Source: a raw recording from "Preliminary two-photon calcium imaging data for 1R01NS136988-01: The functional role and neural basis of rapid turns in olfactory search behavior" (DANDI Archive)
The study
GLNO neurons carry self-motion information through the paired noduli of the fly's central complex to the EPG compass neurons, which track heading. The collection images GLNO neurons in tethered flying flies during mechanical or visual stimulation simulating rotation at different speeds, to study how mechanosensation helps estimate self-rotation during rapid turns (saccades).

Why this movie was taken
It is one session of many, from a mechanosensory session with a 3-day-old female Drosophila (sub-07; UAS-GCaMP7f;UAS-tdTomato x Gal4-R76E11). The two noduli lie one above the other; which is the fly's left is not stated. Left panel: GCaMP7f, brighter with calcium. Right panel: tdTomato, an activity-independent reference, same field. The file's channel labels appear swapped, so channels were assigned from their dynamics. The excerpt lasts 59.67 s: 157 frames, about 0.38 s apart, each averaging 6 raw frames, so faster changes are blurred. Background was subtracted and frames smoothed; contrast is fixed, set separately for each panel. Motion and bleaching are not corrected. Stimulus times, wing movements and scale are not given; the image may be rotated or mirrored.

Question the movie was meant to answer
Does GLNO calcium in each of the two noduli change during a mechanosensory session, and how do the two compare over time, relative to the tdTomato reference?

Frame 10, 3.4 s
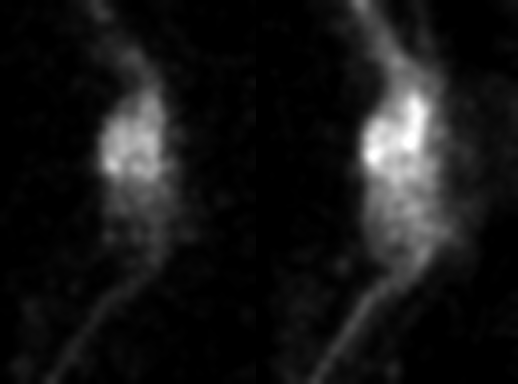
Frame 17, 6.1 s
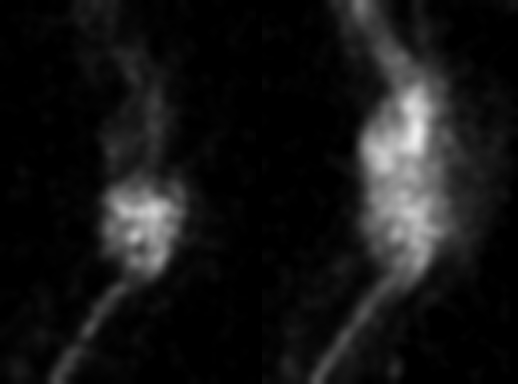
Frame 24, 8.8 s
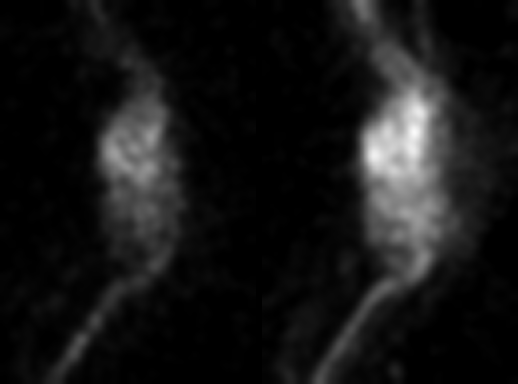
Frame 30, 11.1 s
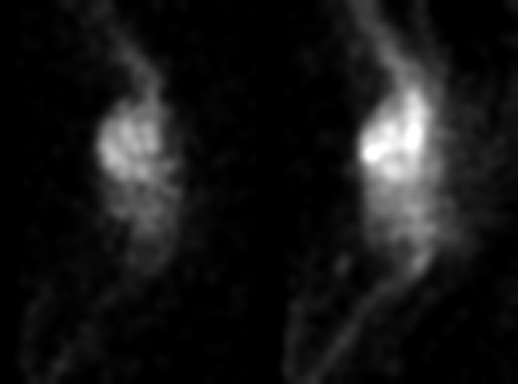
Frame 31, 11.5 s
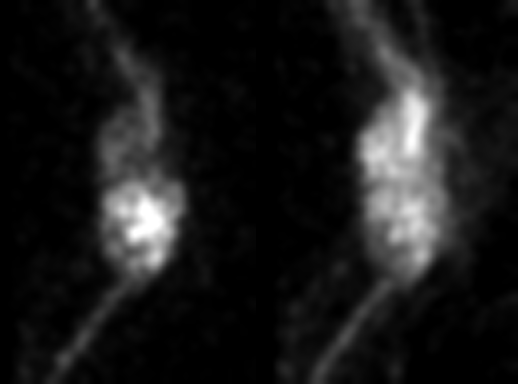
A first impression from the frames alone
Abrupt upper-side onsets fall on a hidden clock of about 9.6 s that the notes missed. The notes tested a 7.6 s repeat and ended favouring irregular dwell times. Realigning their logged events shows a different rhythm. Upper-nodulus step onsets or strong bursts occur at 1.1, 10.7, 20.3, 29.8, 39.4, about 49.0 and 58.5 s, close to every 25 frames with no missing beat; 49.0 s is the weakest, being the end of a burst rather than a fresh step. Upper-to-lower takeovers follow at 11.5, 21.0-21.8, 30.6, 40.2, 49.7 and 59.7 s. Lower-to-upper handovers near 16.4, 26.0, 35.2-35.6 and 45.5-45.9 s have the same spacing, half a cycle away. This suggests a regular stimulus beneath the irregular dwell times and makes free steering alone less likely. Many switches occur in this minute and I chose the phase after seeing them, so chance alignment needs testing. A roughly periodic flight behaviour, or trials joined at fixed lengths, could give the same spacing.

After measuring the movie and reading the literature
Upper nodulus jumps on a 9.55-second beat
In one minute from one fly, the six strongest fresh calcium onsets in one nodulus fall on six of seven beats spaced about 9.55 seconds apart, which points to an outside timed event beneath otherwise irregular switching, although whether that event is the mechanical stimulus could not be tested.

What could not be tested comes first: the file has no stimulus times or wing record, and the sharp beat did not repeat in the two other mechanosensory flies. The claim is therefore about one minute of one fly.

GLNO neurons feed turn-related signals to the two noduli, and here the noduli alternate: when one is bright the other is usually dim (correlation -0.59). The reader's hidden clock is real for upper-side onsets. The six largest upper rises fall at frames 4, 29, 54, 79, 104 and 154, on 6 of 7 beats of a 25-frame cycle. At the seventh, 49 s, the upper nodulus was already near maximum. Because the phase was chosen afterwards, I let the period vary: 0 of 20,000 random draws and 0 of 5,000 dwell-shuffled traces aligned six onsets. The first three beats also predict three of the last four.

The rest of the pattern is looser. The lower nodulus takes over within 1.5 s on 6 of 7 beats, but after 5 s on the first. Its own largest steps share no beat, half-cycle handovers are marginal, and 11 of 17 upper steps are off beat. The slow alternation is not clearly periodic.

An external event is the best account, since behaviour rarely keeps such timing (inference). Slight displacement in the tdTomato panel at most beats fits a mechanical push or a fly movement, but similar shifts occur off beat and the first beat lacks one. Movement alone is unlikely, because five of six onsets remain among the largest in the plain GCaMP/tdTomato ratio and six of six after bleed correction.

Could processing create it? Averaging six raw frames blurs timing but has no 25-frame cycle; fixed contrast and saturation of at most 0.55% cannot make steps. No repeated frames were found. Excerpting leaves only seven beats, and trials joined every 150 raw frames remain possible, though the lower nodulus changes only ordinarily across beats.

One of two other mechanosensory flies has suggestive steps at this period, uncorrected and not preferred by a free scan. The three visual movies show no 9.55 s beat and instead slow power near 12.3 s.

The record gives no period or result. The nearest paper opened is turn-coding P-EN calcium in the noduli of walking flies. What remains new is regular one-sided GLNO onsets in a mechanosensory flight session. If the log shows a stimulus at these times, the rhythm itself is merely experimental design, and the response and handover are the biology.

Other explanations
1. Roughly periodic flight behaviour (about 0.08). For: irregular off-beat switches and no replication. Against: six onsets within 0.045 s of a fixed period is tighter than expected of behaviour (inference).
2. Fixed-length trials joined end to end (about 0.08). For: 25 bins is 150 raw frames at 15.686 Hz (record), a round number. Against: lower-nodulus changes at beats are ordinary (-18 to +4 units, ranks 0.12-0.62). In some beats lower was already low, so this is not decisive. Joined trials would still require a response locked to trial start.
3. Brain movement or focus change as sole cause (about 0.04). For: displacement at several beats. Against: ratio rises survive bleed correction, only one nodulus rises, and the first beat lacks displacement.
4. Chance alignment chosen afterwards (<0.01): checks.
5. A second event half a cycle later (about 0.3; compatible with the best explanation): marginal, with displacement near 15.7, 26 and 45.5 s.

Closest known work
Nearest: PMC5440168 (opened at passages). P-EN calcium in the paired noduli follows angular velocity in walking flies. Same: left-right noduli turn signals. Different: P-EN, not GLNO; walking in darkness; no imposed mechanical stimulus or beat.
PMC7793622 (opened at passages): LNa neurons, LAL to noduli, respond directionally to airflow. Different cell type and stimulus.
PMC6283239 (opened at passages): anatomy of the LAL/gall-to-NO1 neuron, illustrated from line R76E11; the passages read give no physiology.
PMC10175609 (opened at passages): locust noduli columnar neurons tuned to simulated turns; discusses GLNO/TN as candidate asymmetric input.
Left as new: in one fly, regular upper-side GLNO onsets during a mechanosensory flight session. Paywalled work was not searchable here.

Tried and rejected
- A 9.6 s rhythm in the slow upper-minus-lower state: comb p=0.13, 0.06 and 0.066 in the three mechanosensory movies.
- A beat in the lower nodulus's own largest steps: 3 of 6, p=0.40.
- A clear half-cycle event: marginal.
- tdTomato displacement components as a clock: 0.09-0.11 at lag 25.
- Background rises near 26 and 47 s are off beat.
- A 12.3 s step beat in this movie: not significant.

